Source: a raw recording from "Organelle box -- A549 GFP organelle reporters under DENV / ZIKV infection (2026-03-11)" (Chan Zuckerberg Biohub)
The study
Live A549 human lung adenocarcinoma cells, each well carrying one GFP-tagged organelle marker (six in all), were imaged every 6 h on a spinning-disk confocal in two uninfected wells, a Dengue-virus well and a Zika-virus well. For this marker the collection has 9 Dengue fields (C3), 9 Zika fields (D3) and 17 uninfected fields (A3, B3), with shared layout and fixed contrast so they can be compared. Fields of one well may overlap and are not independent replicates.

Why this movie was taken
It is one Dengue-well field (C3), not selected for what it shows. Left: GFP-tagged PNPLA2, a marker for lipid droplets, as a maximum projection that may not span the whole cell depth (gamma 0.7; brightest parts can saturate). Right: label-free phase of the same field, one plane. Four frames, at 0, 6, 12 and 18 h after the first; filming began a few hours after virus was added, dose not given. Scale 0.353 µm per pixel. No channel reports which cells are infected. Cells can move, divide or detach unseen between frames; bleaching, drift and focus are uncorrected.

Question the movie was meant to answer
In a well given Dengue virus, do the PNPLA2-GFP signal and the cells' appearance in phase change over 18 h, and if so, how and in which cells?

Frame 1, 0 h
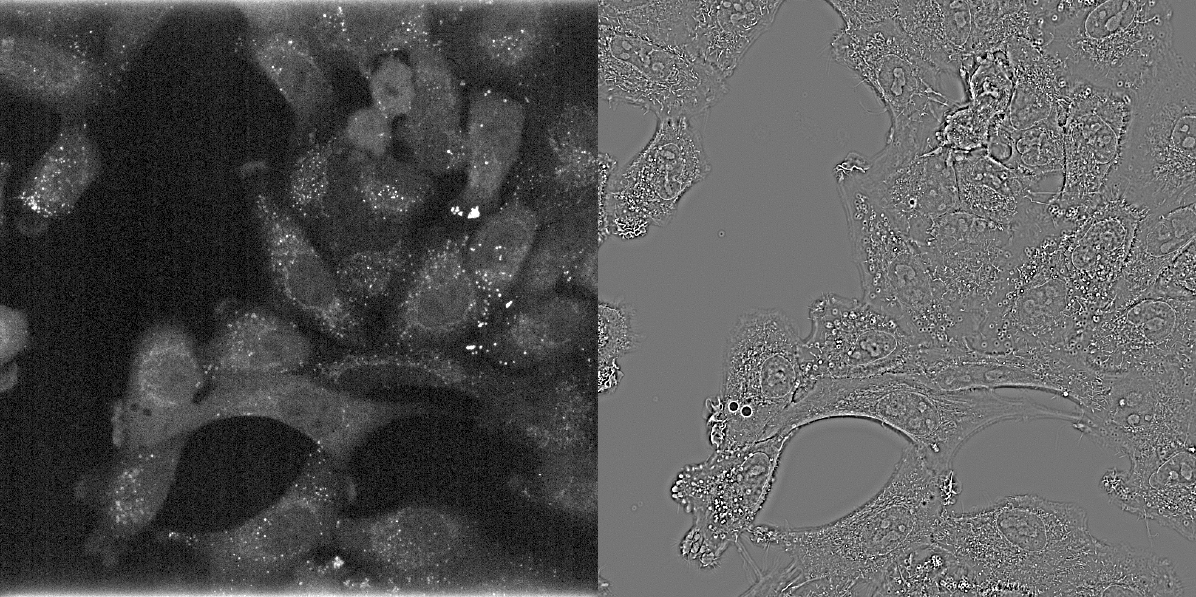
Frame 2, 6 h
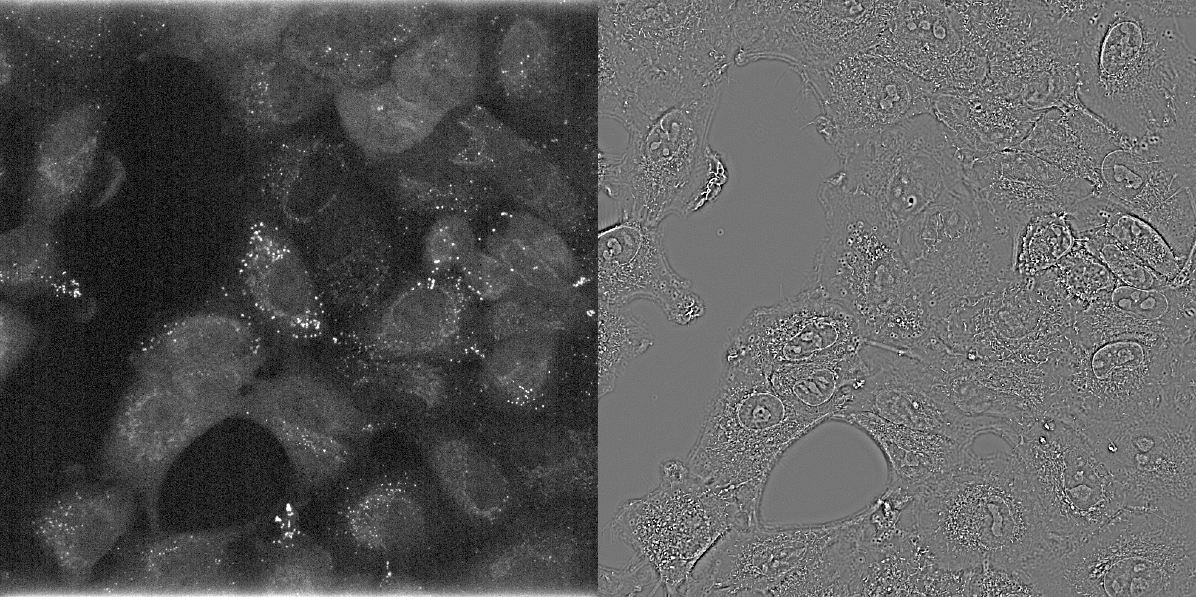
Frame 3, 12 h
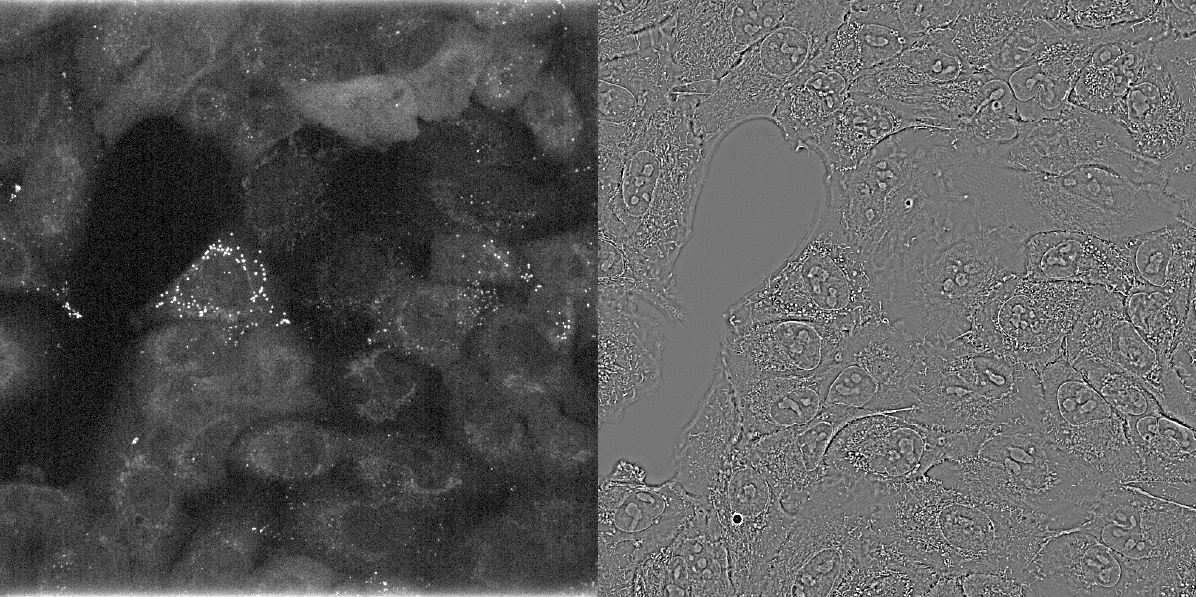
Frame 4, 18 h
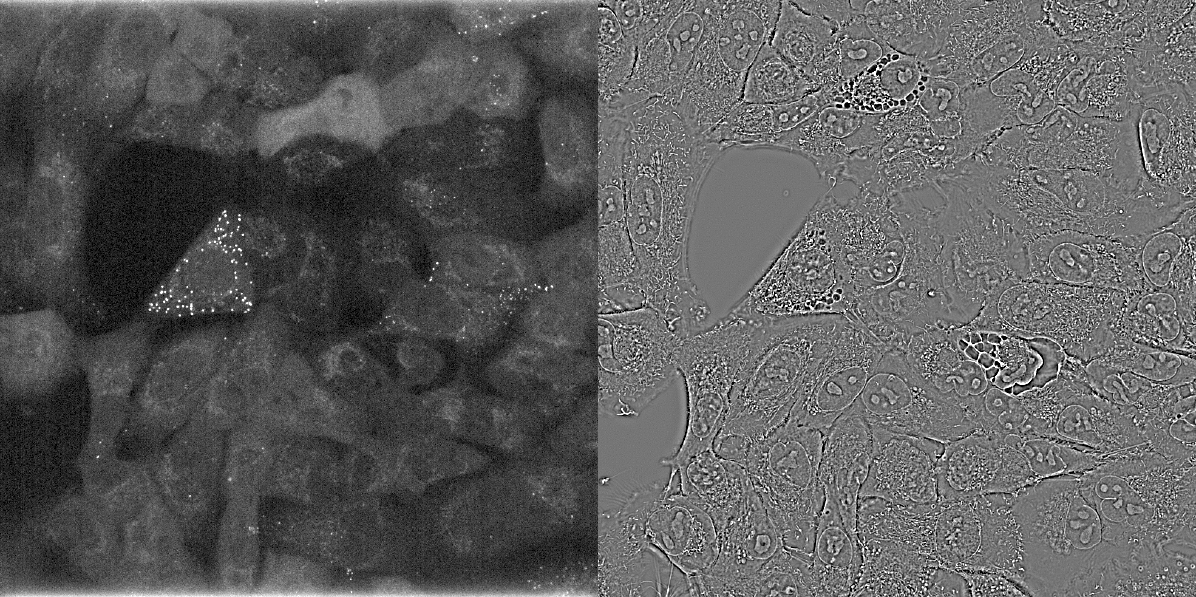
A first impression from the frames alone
One cell brightens its PNPLA2 bodies while most of the sheet loses puncta, then holds that state. The cell, probably the same throughout, starts with ordinary fine puncta, has about as many but larger and roughly twice as bright by 6 h, and keeps them to 18 h while most cells lose theirs. Gain at constant number fits more lipase per droplet, droplet growth, or clusters unresolved in projection, rather than formation of many new droplets. The bodies also look notably uniform in size, although saturation could hide differences. It could be a cell with stalled lipolysis, where lipase docks but fat is not consumed, an uninfected cell among infected ones, or the reverse. The movie cannot choose.

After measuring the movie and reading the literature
One cell's lipid droplets brighten while neighbours' fade
In a well given dengue virus, spots of a fat-digesting enzyme in one cell at the edge of a gap brightened more than threefold within 12 hours, with little change in number, while most bright spots elsewhere in the field faded; similar spot-rich cells also occur in uninfected wells, so nothing ties this cell to the virus.

Not testable here, and so left open: whether the bodies contain neutral lipid, whether lipolysis is stalled, and whether this cell is infected. The claim covers one cell, found in 1 of 6 movies.

That cell, at the edge of the large gap, does what the first reader saw, with corrections. Its PNPLA2-GFP bodies brighten about 2.5-fold by 6 h and at least 3.5-fold by 12 h, so the change is unfinished at 6 h. Number is near constant at a low threshold (75, 77, 83, 93) but rises from 20 to 69 at a high one, as dim spots brightening would give, though some new bodies are possible. They do not measurably enlarge; fitted width is flat and at the sampling limit. Their uniformity at 12 and 18 h is best read as clipping. The rise survives moving the outline by 4 px.

Could the processing have made it? Clipping makes the fold change a minimum. The maximum projection may omit depth, so a change in this cell's height is not excluded; a whole-field focus error is unlikely, since other puncta saturate at 0 h and phase bodies are sharp. Diffuse signal is flat while punctate share doubles.

Are the bodies there beforehand? GFP spots sit on phase-textured bodies more than spots jittered within the cell, at all four times including 0 h (p = 0.002 each). Against this, the reverse test was near random at 0 and 18 h and shift correlations are low. I infer more reporter on pre-existing droplets, with sub-resolution growth inseparable. Cell identity from 6 to 12 h is plausible, unproven.

Bright puncta outside the cell fall from 385 to 109. Per textured area, fields in the dengue and Zika wells fall 66-80% (4 of 4) and uninfected fields 15% and 36% (2 of 2), so the contrast is of degree, with one well per virus and differing density.

The cell is not special to dengue. Uninfected B3 has equally punctum-rich neighbourhoods, and in uninfected A3 a right-edge cell or pair brightens from 0 to 6 h at unchanged number, identity uncertain. Brightening that holds to 18 h appears in 0 of 5 other movies.

Nearest opened paper: PMC11721518, on regulated GFP-ATGL loading; what is left as new is one cell's time course. Dengue is reported both to lower droplet volume and raise droplet number. My search was limited. Neutral-lipid dye, unsaturated stacks and viral staining in more wells would decide.

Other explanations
1. Droplet growth below resolution with PNPLA2 following surface: width at the sampling limit neither supports nor excludes it; about 30%, overlapping the main explanation. 2. Stalled lipolysis: not testable without fat or activity readout; ATGL inhibitors exist (abstracts only); about 10%. 3. Uninfected or late-infected cell among infected ones, or the reverse: for, fields in the DENV and ZIKV wells lose 66-80% of bright puncta per textured area and two uninfected fields 15% and 36%; against, one well per virus, differing density, 1 cell only, a similar switch in an uninfected well, no infection readout; about 15%. 4. Focus, depth or projection: other puncta in the same 0 h frame saturate, spot width is unchanged and 0 h phase bodies are sharp, so a whole-field error is unlikely; a change in this cell's height within a partial projection is not excluded; about 10%. 5. A different cell at 12 h: about 15% for that link only; the 0-6 h rise would survive.

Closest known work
Nearest, PMC11721518 (passages read): GFP-ATGL on droplets depends on DFCP1 in starved cells; same reporter idea and variable loading, no virus and no single tracked cell in the passages read. Left as new: only one cell's switch over time in a DENV-given field. PMC3669214 (passages read): PNPLA-family proteins split between droplet and cytoplasmic pools. PMC4232254 (passages read): ARFGAP1 on droplets in some but not all hepatocytes, a different protein. PMC3185800 (passages read): dengue lowers droplet volume by autophagy; fits the fade, not the bright cell. PMC2760139 (passages read): dengue raises droplets about threefold in BHK cells at 48 h; opposite to the fade. PMC7662613 (passages read): review, biogenesis then lipophagy. PMC7316345 (opened, no match to the words searched; abstract): ATGL in hepatitis C assembly. PMC5739538, PMC5832925 (not opened, abstracts): HIG2/HILPDA inhibits ATGL.

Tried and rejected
Body enlargement: not supported, width flat. Uniform size: clipping explains it. Whole-cell brightening: diffuse signal flat. Strictly constant number: fails at a high threshold. GFP at automatically detected phase spots: near random at 0 and 18 h, since that detector takes all phase texture; the spot-centred jitter test replaced it. Fade absent in uninfected wells by raw count (198 to 212, 268 to 318): narrowed, since per textured area those fields also fall, 36% and 15%; textured area is a rough stand-in for cell cover. The Zika bottom cell has persistent puncta but does not brighten. The B3 cell's puncta dim, contrast 83 to 60. Folder other9, which I had not opened, was visible; I listed its file names only and measured nothing in it.

